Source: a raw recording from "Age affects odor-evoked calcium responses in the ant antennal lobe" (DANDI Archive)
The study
The authors image odour responses in the antennal lobe of clonal raider ants (Ooceraea biroi) and ask whether odour coding differs between nurse-like ants about two weeks old and forager-like ants about two months old. Ants received five general odorants, two alarm pheromones or paraffin oil solvent; odours were at 3% or 48%.

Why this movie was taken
It is one of many recordings in that comparison, here a 15-day-old line B worker given 3% propionic acid, a general odorant, triggered from 2.4 to 7.4 s. GCaMP6s (brighter when calcium rises) is in Orco-positive olfactory sensory axons in the glomeruli. Two-photon, right lobe; up is lateral, right anterior, though the picture may be rotated or mirrored. Top: mean of 4 planes 25-70 µm deep; bottom: 4 planes 85-130 µm deep. Left: fluorescence; right: change from the first 3 volumes (dark grey none, brighter a rise, black a fall). 40 volumes, 1.21 s apart, 0 to 47.18 s; 0.385 µm per pixel. Only 8 of 33 planes are used, so some glomeruli are missed. Planes were aligned in x and y only: depth shifts can cause flicker or mottling, and bleaching slow dimming.

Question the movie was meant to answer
Does calcium in the glomeruli change around the odour stimulus, and if so where and when?

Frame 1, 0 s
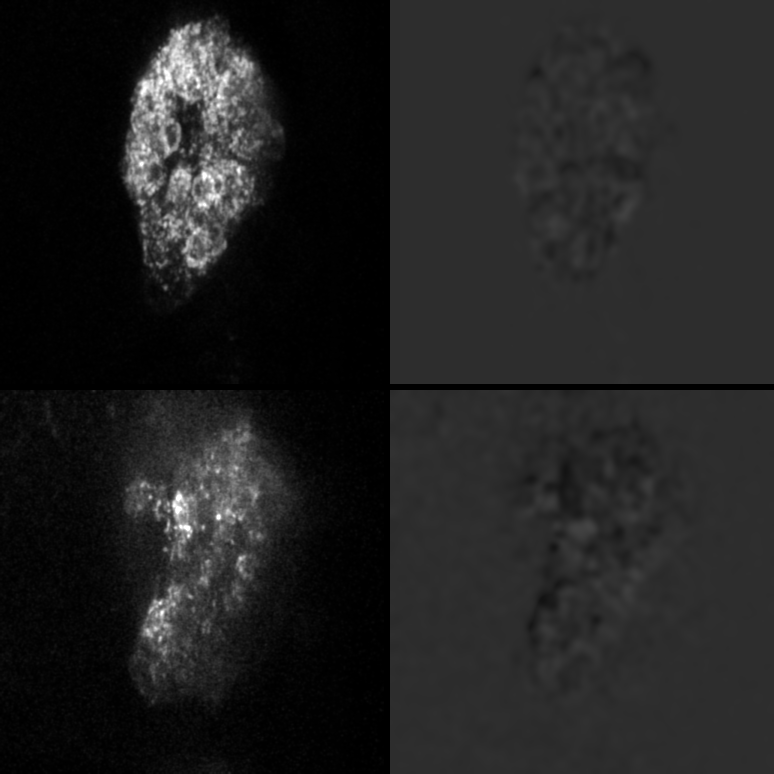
The olfactory sensory neurons of this ant's antenna send their axons into the antennal lobe, where in insects generally axons carrying the same odorant receptor converge on one glomerulus and pass their signal to projection neurons and local interneurons. Orco is the co-receptor that odorant receptors need to form a working channel. When an odour opens these channels, the neurons fire, calcium enters their terminals and drives transmitter release, and GCaMP6s brightens, so the signal reports the lobe's input rather than its output. Clonal raider ants have about 500 glomeruli, so an odour could be encoded by which few light up. The test here is weak propionic acid; in flies many acids are detected by ionotropic receptors that do not need Orco, so this labelled population may respond sparsely.

The terminals are now at rest, before odour. Their resting GCaMP6s signal already outlines packed glomeruli in the shallow planes, several with bright rims where axon endings probably concentrate, around a dim core that probably holds few Orco-positive endings. Deeper terminals look fainter and patchier, partly because tissue scatters light. No glomerulus stands out in the change map; its weak mottling, including one slightly brighter deep patch, sets the noise level, and this volume is itself part of the baseline.

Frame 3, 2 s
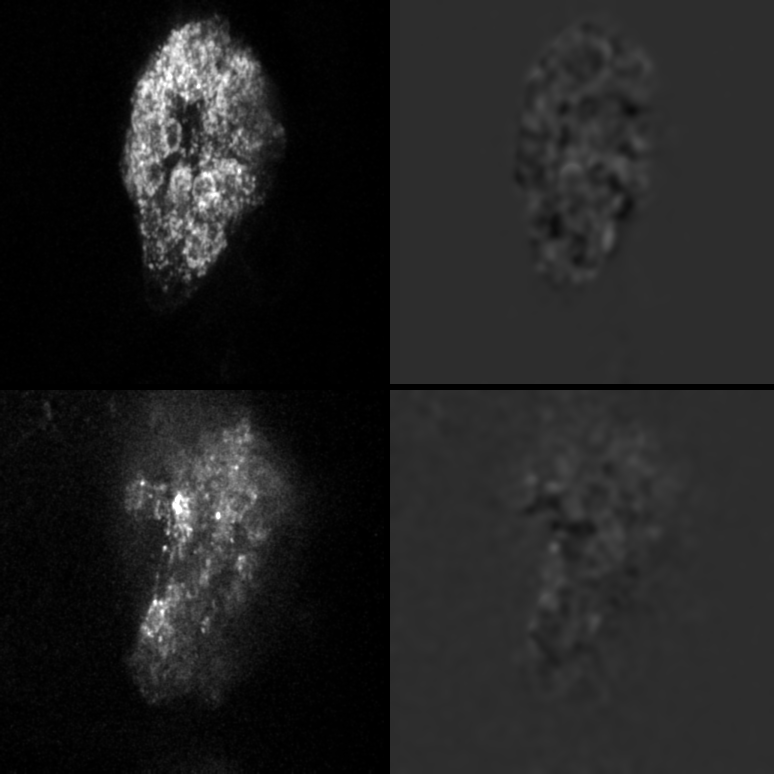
The olfactory sensory terminals are still at rest: none of the sampled glomeruli shows a coherent calcium rise. This volume is taken at about 2.4 s, just as the odour is triggered, and propionic acid probably needs extra time to travel to the antenna and into its sensilla before receptors can open. Small rises and falls sit side by side across the shallow glomeruli. A streak along one lobe edge goes from a fall at 1 s to a rise now, while a nearby rimmed glomerulus loses its crisp outline. Rim and core exchanging brightness like this fits a slight depth shift of the tissue better than firing, which should raise calcium across the terminals of a whole glomerulus.

The noise level is therefore higher than the first volume suggested. This is also the last baseline volume, so a convincing response should fill a glomerulus and persist over several volumes.

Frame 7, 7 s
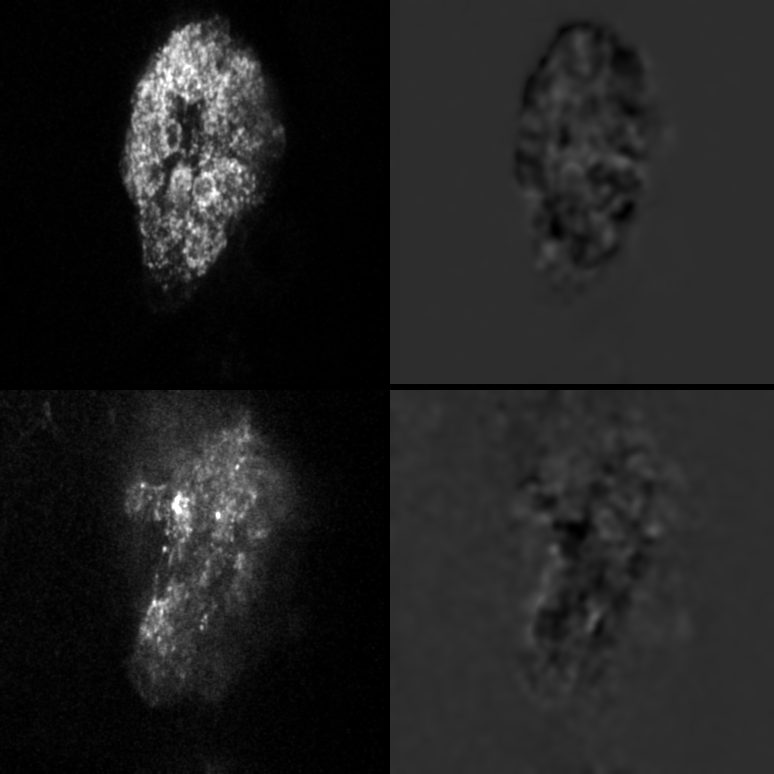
The olfactory sensory terminals have now had almost the whole propionic acid pulse, and the first candidate response is a fall in signal, not a rise. From 6 to 7 s, shallow terminals in a compact area on one flank of the broad end of the lobe, about 20 µm across, dim by roughly 10% while their fine pattern of axon endings stays the same. Terminals whose ongoing firing is reduced would dim like this, either because the acid suppresses the neurons or because local interneurons inhibit their endings. In flies, propionic acid lowers calcium in some glomeruli of Orco-expressing axons (PMC5960692). The change is still small, so slow tissue movement could also produce it. Bleaching is a poor explanation, because the shallow terminals were about 3% brighter than rest at 4 s.

Other changes look more like movement. A thin dark rim along much of the lobe's edge follows the outline rather than glomeruli, and a deep streak of rise recurring from 4 s is narrower than a glomerulus and has a dark flank. The deep fall beside the brightest axon cluster was there before odour could act and has deepened. No sampled glomerulus shows a rise that fills it and persists.

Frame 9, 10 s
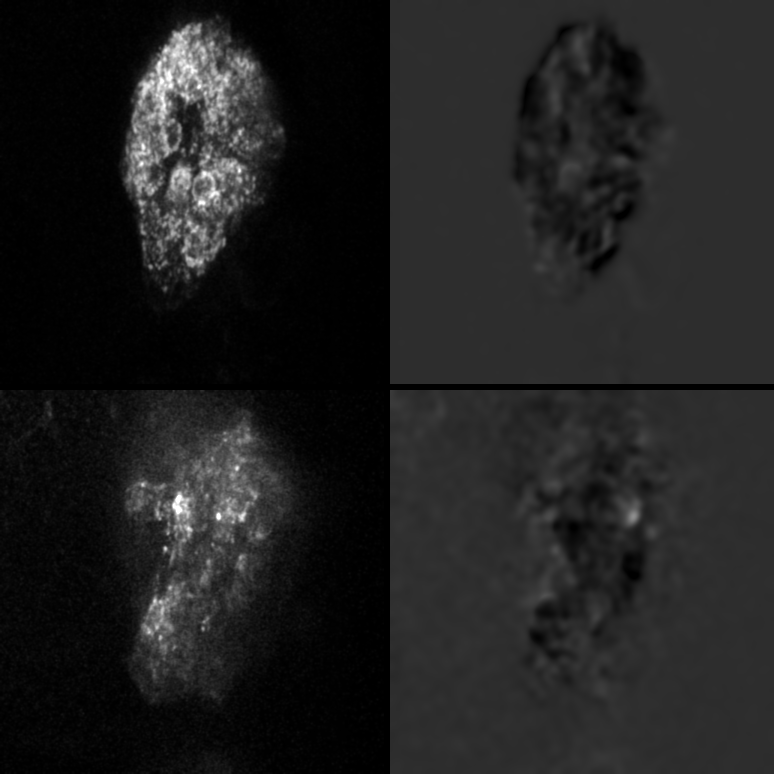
One small group of deep olfactory terminals now gives the first plausible sign of calcium entry. A compact spot about 6 µm across, on the side of the deep lobe opposite the brightest axon cluster, is about 20% above rest at 8 s and 50% above at 10 s, and the terminals there also look brighter in the fluorescence itself. The same spot brightened in the same volumes in another propionic acid trial on this ant and not in its solvent trial, which favours an odour response over chance movement. The trigger ended at 7.4 s, but delivery takes time: in another ant given strong alarm pheromone, a deep glomerulus brightened about 3 s after the trigger. This response is slower still, so slow build-up of weak odour or firing at odour offset are both possible.

The shallow terminals show no glomerular rise. Instead their fall spreads over more of the lobe, and the area on the flank of the broad end is now almost 20% below rest with its fine pattern preserved. The same areas dim in the other propionic acid trial, so odour-evoked suppression is now a better candidate than bleaching, although an odour-evoked shift of the brain would also repeat. Paired light and dark bands along one edge show that some movement occurs as well. A neighbouring deep patch was already falling at 8 s and has darkened further.

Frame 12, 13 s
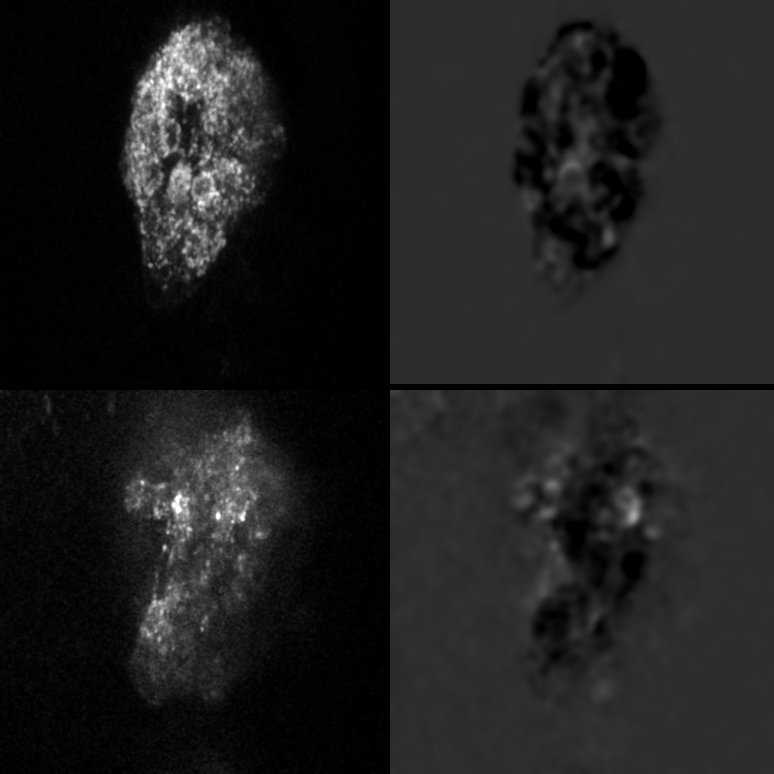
The small group of deep olfactory terminals holds a plateau about 60% above rest through all three new volumes, so its rise was not one-volume flicker. Slow GCaMP6s reporting lingering calcium could level off like this. The change extends into a curved rim around a dimmer core, and scattered small rises have strengthened in the lobule beside the brightest axon cluster. Its neighbour's fall also persists, so displacement is not excluded; a decay toward rest, independent of the neighbours, would be better evidence for calcium.

The stronger event is among the shallow terminals, where falls deepen and merge over much of the lobe. The area on the flank of the broad end declines smoothly, from about 23% to 32% below rest, and its fine pattern of axon endings hardly changes. Displaced tissue should bring different endings into the sampled planes, so a drop in resting calcium, from direct suppression of the neurons or inhibition of their terminals, fits this area better than movement. An identical decline occurred in the ant's other propionic acid trial, whereas solvent gave only about 7%. One central glomerulus gains a faint bright outline while a lower rimmed one loses definition, so some movement continues.

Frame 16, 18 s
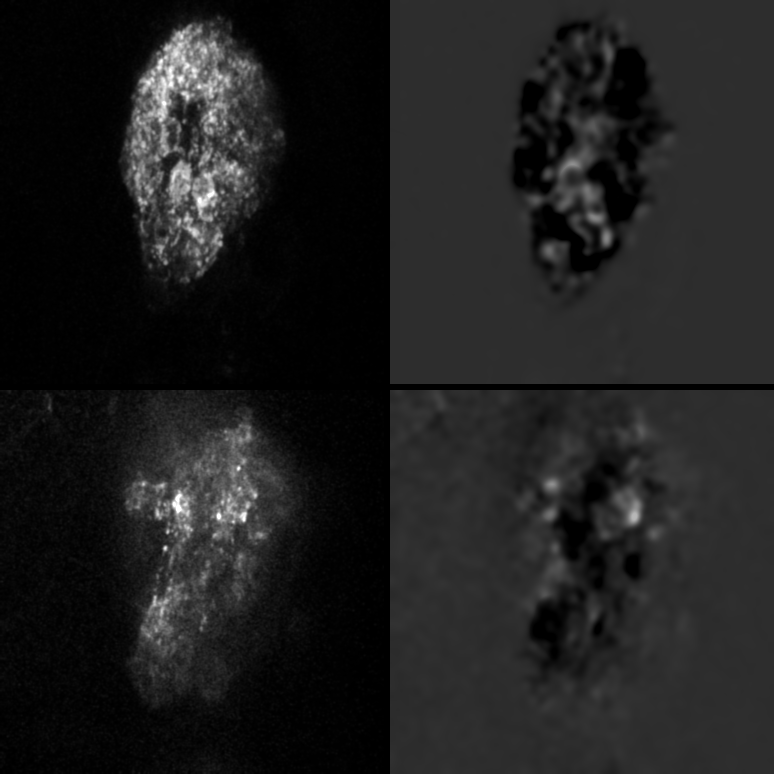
The lobe most likely shifted between 17 and 18 s, and this, rather than odour-evoked firing, best explains the sudden change in the shallow terminals. From 13 to 17 s their pattern barely altered. Then, within one volume, several central glomeruli and neighbouring narrow bands brightened while the falls around them sharpened. The rimmed glomerulus loses its clear ring and dim core, its neighbours change outline, and the tapered end of the lobe looks shorter. Calcium entry should brighten terminals without reshaping their glomeruli, and this comes more than 10 s after the odour trigger ended. A muscle contraction or gut movement could have displaced the brain, though neither is visible here.

The shift also separates the other changes. The dimmed shallow area on the flank of the broad end stays about 35% below rest through it, and the deep spot stays about 70% above rest, while the compact fall beside that spot suddenly lightens. The first two therefore depend little on this movement, as expected if terminals there have lowered and raised calcium; the compact fall depends on tissue position. The deep spot shows no decay yet, about 8 s after appearing. GCaMP6s usually fades within a few seconds once firing stops, so its neurons would have to be still firing or still holding calcium.

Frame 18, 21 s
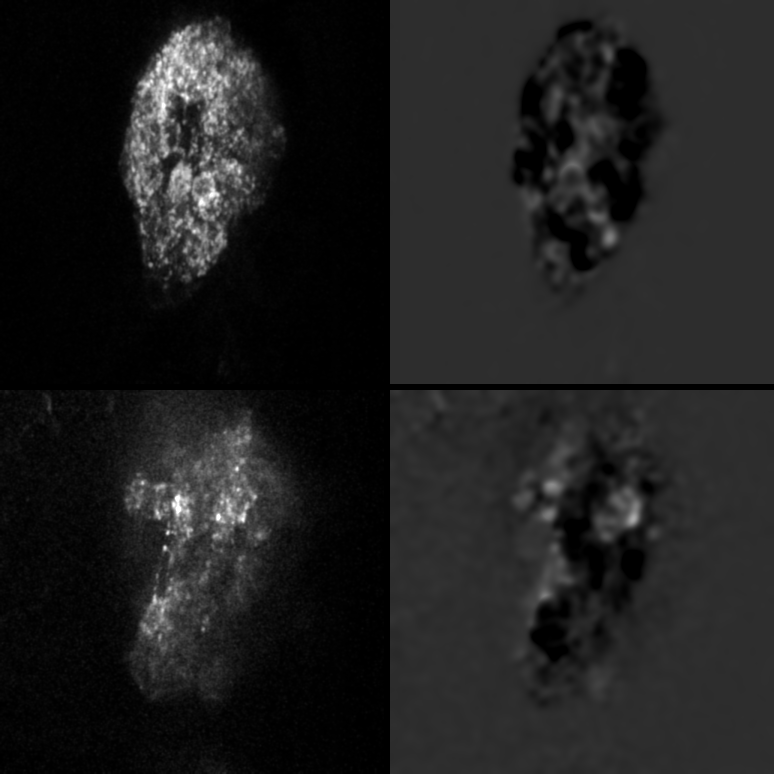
The lobe springs back almost completely between 19 and 21 s, after barely changing from 18 to 19 s. Among the shallow terminals, the central rises that appeared abruptly at 18 s weaken within one volume, and the winding band near the tapered end breaks up, leaving one small spot. The rimmed glomerulus regains its ring and dim core as it dims. Falling calcium alone could dim these terminals, but the returning outline fits reversed displacement better, which supports the earlier reading of the 18 s jump.

Some deep terminals carry the same signature: a thin axon strand below the brightest cluster becomes crisper while falls extend through the terminals beside it. The deep rise has two parts that behave differently. Its inner extension gains at 19 s and slips back by 21 s with the lobe, so it probably reflects displacement, whereas the spot where the rise began changes little and is still about 60% above rest about 11 s after it appeared. The dimmed shallow area on the flank of the broad end likewise stays about 30% below rest, whichever way the lobe moves. These two lasting changes are therefore the best candidates for altered calcium.

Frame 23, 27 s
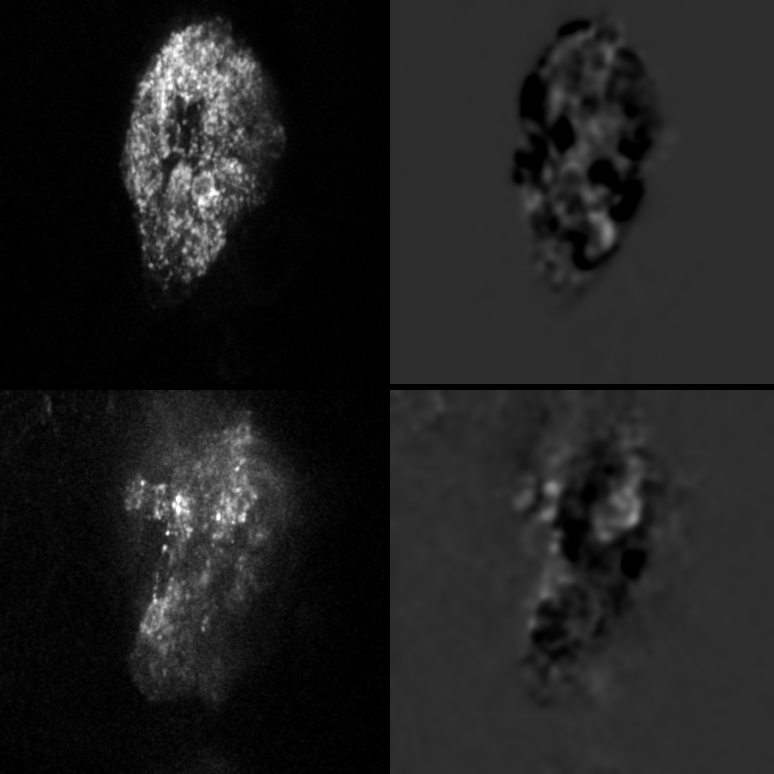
The shallow olfactory terminals on the flank of the broad end now recover toward resting brightness, and the deep spot begins to fade. The dimmed shallow area climbs steadily from about 30% to 15% below rest, with its fine pattern still largely intact, as expected when suppression or inhibition wears off. Bleaching would not reverse. Tissue sliding back could look similar, but the same recovery with the same timing occurred in the ant's other propionic acid trial and not with solvent. A fall near the tapered end also shrinks and deep falls in the lower lobe weaken, while falls on the opposite flank stay dark, so not all of the dimming shares one cause.

The deep spot eases from about 60% to 50% above rest about 17 s after it appeared, which is the first decay. Around it the rise spreads inward, away from where it started. That extension did not appear in the other propionic acid trial and probably reflects tissue drifting in depth. The adjacent compact fall stays stable while the spot fades.

Slow movement continues near the tapered end, where the small spot left at 21 s grows into a curved band of rise lined by a dark outer rim, as expected if the lobe's edge shifts inward.

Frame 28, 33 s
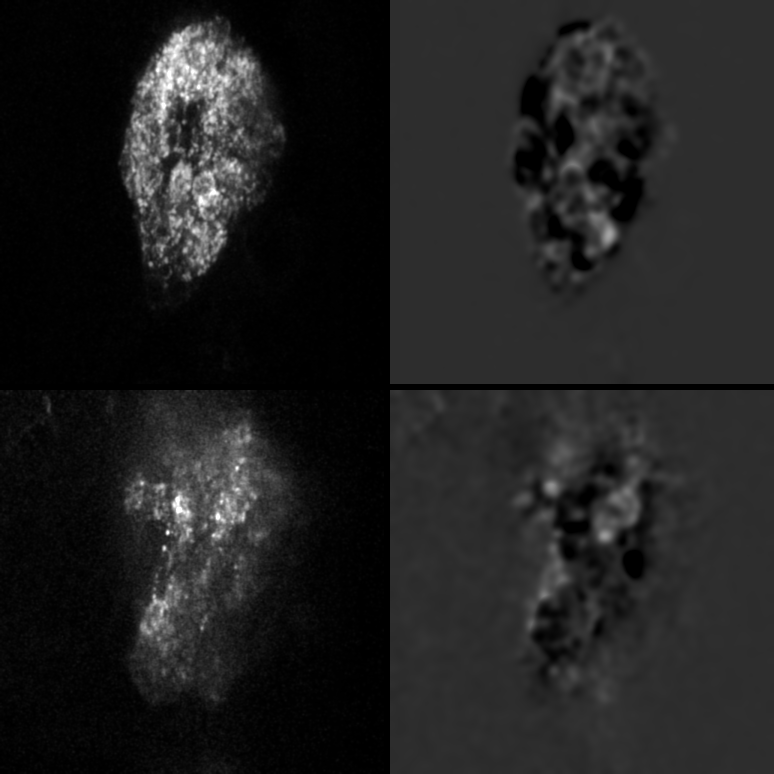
Both candidate responses now move clearly toward rest, and no sampled group of olfactory terminals shows a new odour-like calcium rise. The deep spot fades from about 40% to 25% above its resting level, while the compact fall beside it does not follow. A lasting displacement should not relax in one spot alone, so slow clearance of calcium, or firing that dies away, fits better. The inward extension of the rise stays bright and probably still reflects drift. In the shallow planes, the area on the flank of the broad end returns to about 5% below rest, which supports a reversible loss of calcium over bleaching.

The lobe also keeps creeping. The dark rim outside the curved band near the tapered end shrinks to a short remnant by 33 s, while the band itself becomes patchier. That weakens a steady inward shift of this edge and suggests that the local displacement changes or partly reverses. The elongated glomerulus beside the rimmed one gains a sharper outline, and a faint ring of rise appears at the broad end. Outlined gains like these fit glomerular borders entering the sampled planes better than whole glomeruli being driven. In the deep planes, a narrow rise strengthens along one margin of the lower lobe, directly beside persistent falls, again as expected from sliding tissue.

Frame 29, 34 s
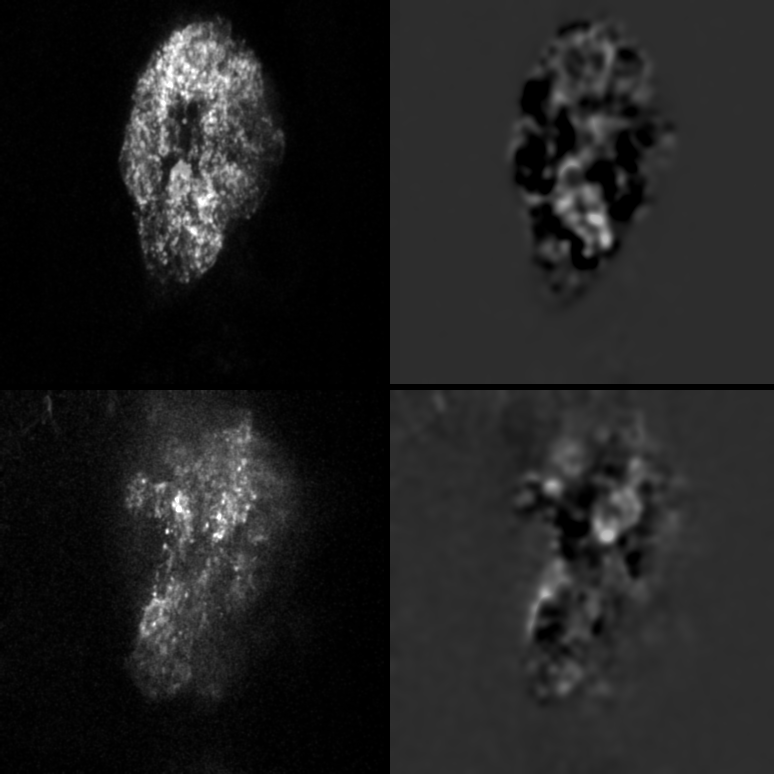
The lobe most likely jumps again between 33 and 34 s, repeating the displacement inferred at 18 s. The shallow terminals of the central glomeruli and those running toward the tapered end brighten together within one volume, while falls deepen along both flanks. The rimmed glomerulus again loses its ring and dim core, and the tapered end looks blunter. A second event with this signature, nearly 27 s after the odour trigger ended, points to an intermittent body movement such as a muscle or gut contraction rather than delayed firing, although spontaneous activity could add to it.

The deep terminals change in the same volume: the rise along the lower lobe's margin sharpens, and the compact fall near the bright patch suddenly shrinks and lightens. That fall is therefore probably set by tissue position, not by lasting inhibition. The inner end of the bright patch brightens sharply with the jump, so it too follows position. The spot where the patch first appeared does not change at all and stays about 25% above rest on its slow way down, which fits fading calcium there better than displacement.

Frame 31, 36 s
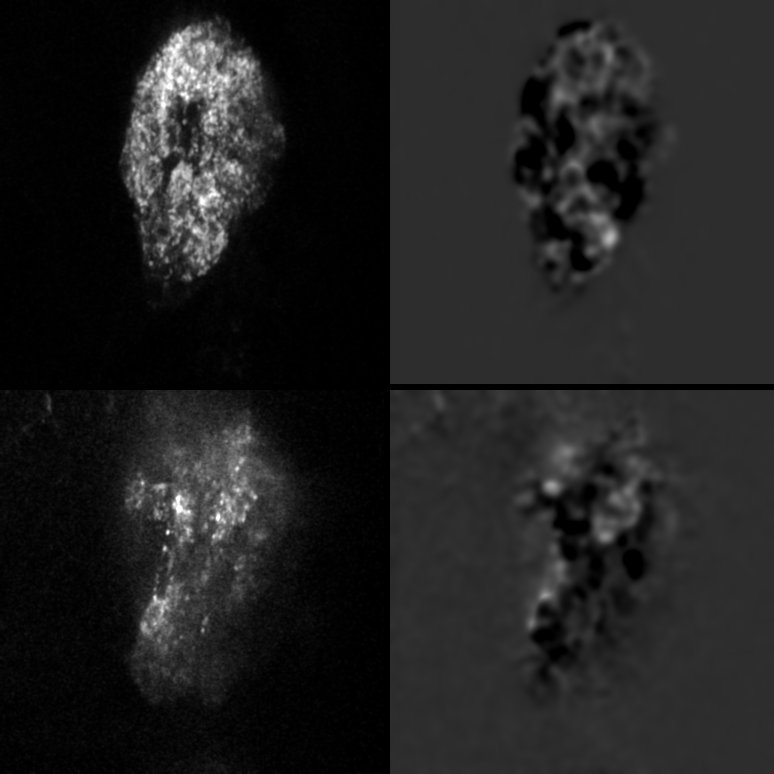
The lobe most likely springs back between 35 and 36 s, after holding its displaced position for about two volumes. Among the shallow terminals, the central rises weaken together within one volume, leaving a bright remnant near the tapered end, and the rimmed glomerulus regains its ring. The same return followed the 18 s jump after a similarly short hold. Two brief out-and-back excursions about 16 s apart suggest a recurring body movement, perhaps a gut or muscle contraction, better than delayed firing, although two events cannot establish a rhythm.

The deep terminals reverse in the same volume: the rise along the lower lobe's margin shortens, falls spread beside it, the compact fall regrows and the axon strand becomes crisper. The deep patch also dims, but mainly at its inner end, which had brightened with the jump. The spot where the patch began is about 15% above rest, continuing its slow decline without a step. About 28 s after the trigger ended, most of the remaining bright patch therefore lies outside the original spot and is better explained by displaced tissue.

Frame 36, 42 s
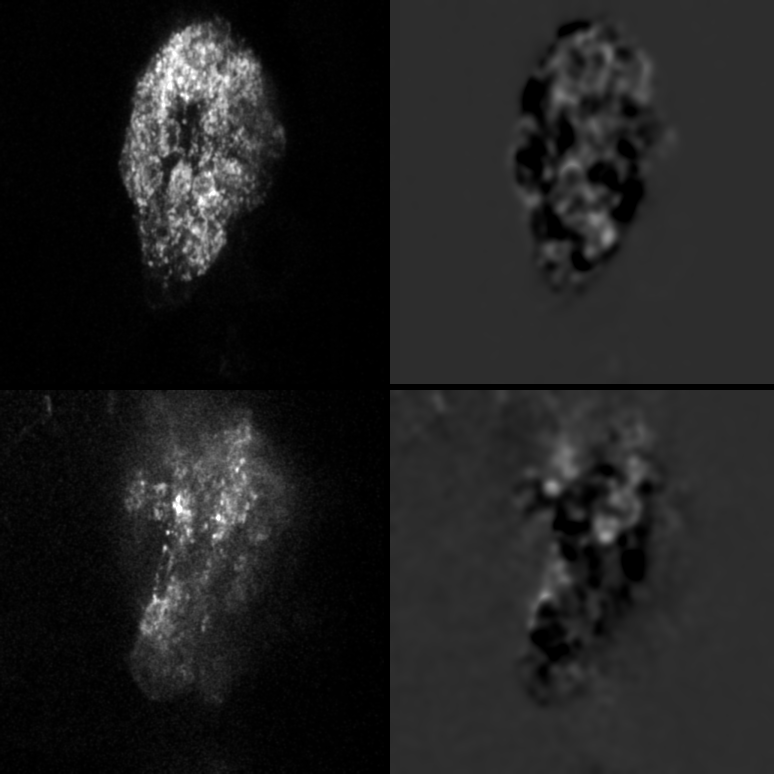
The lobe mostly settles after its 36 s return, and the two candidate odour responses are almost over. The dimmed shallow terminals on the flank of the broad end are back at resting brightness, and the deep spot is only 10-17% above rest about 35 s after the trigger ended. A bright rim around a dimmer core remains in the deep planes, but it lies mainly to the inner side of where the rise began. It has not decayed in step with the spot, so it probably reflects terminals brought into the sampled planes.

No sampled group shows a new odour-like calcium rise. In the shallow planes, the bright remnant near the tapered end fades by 38 s as a dark rim lengthens outside it, then both change little. This looks like the last part of the spring-back, with the lobe's edge resting slightly inward again, rather than calcium clearing from one glomerulus. Among the deep terminals, the rise extends from the bright patch toward the lobe's upper end by 38 s, while the compact fall below becomes longer; opposite changes side by side again favour local displacement. No third jump occurs, although at the earlier 16 s spacing none would yet be due.

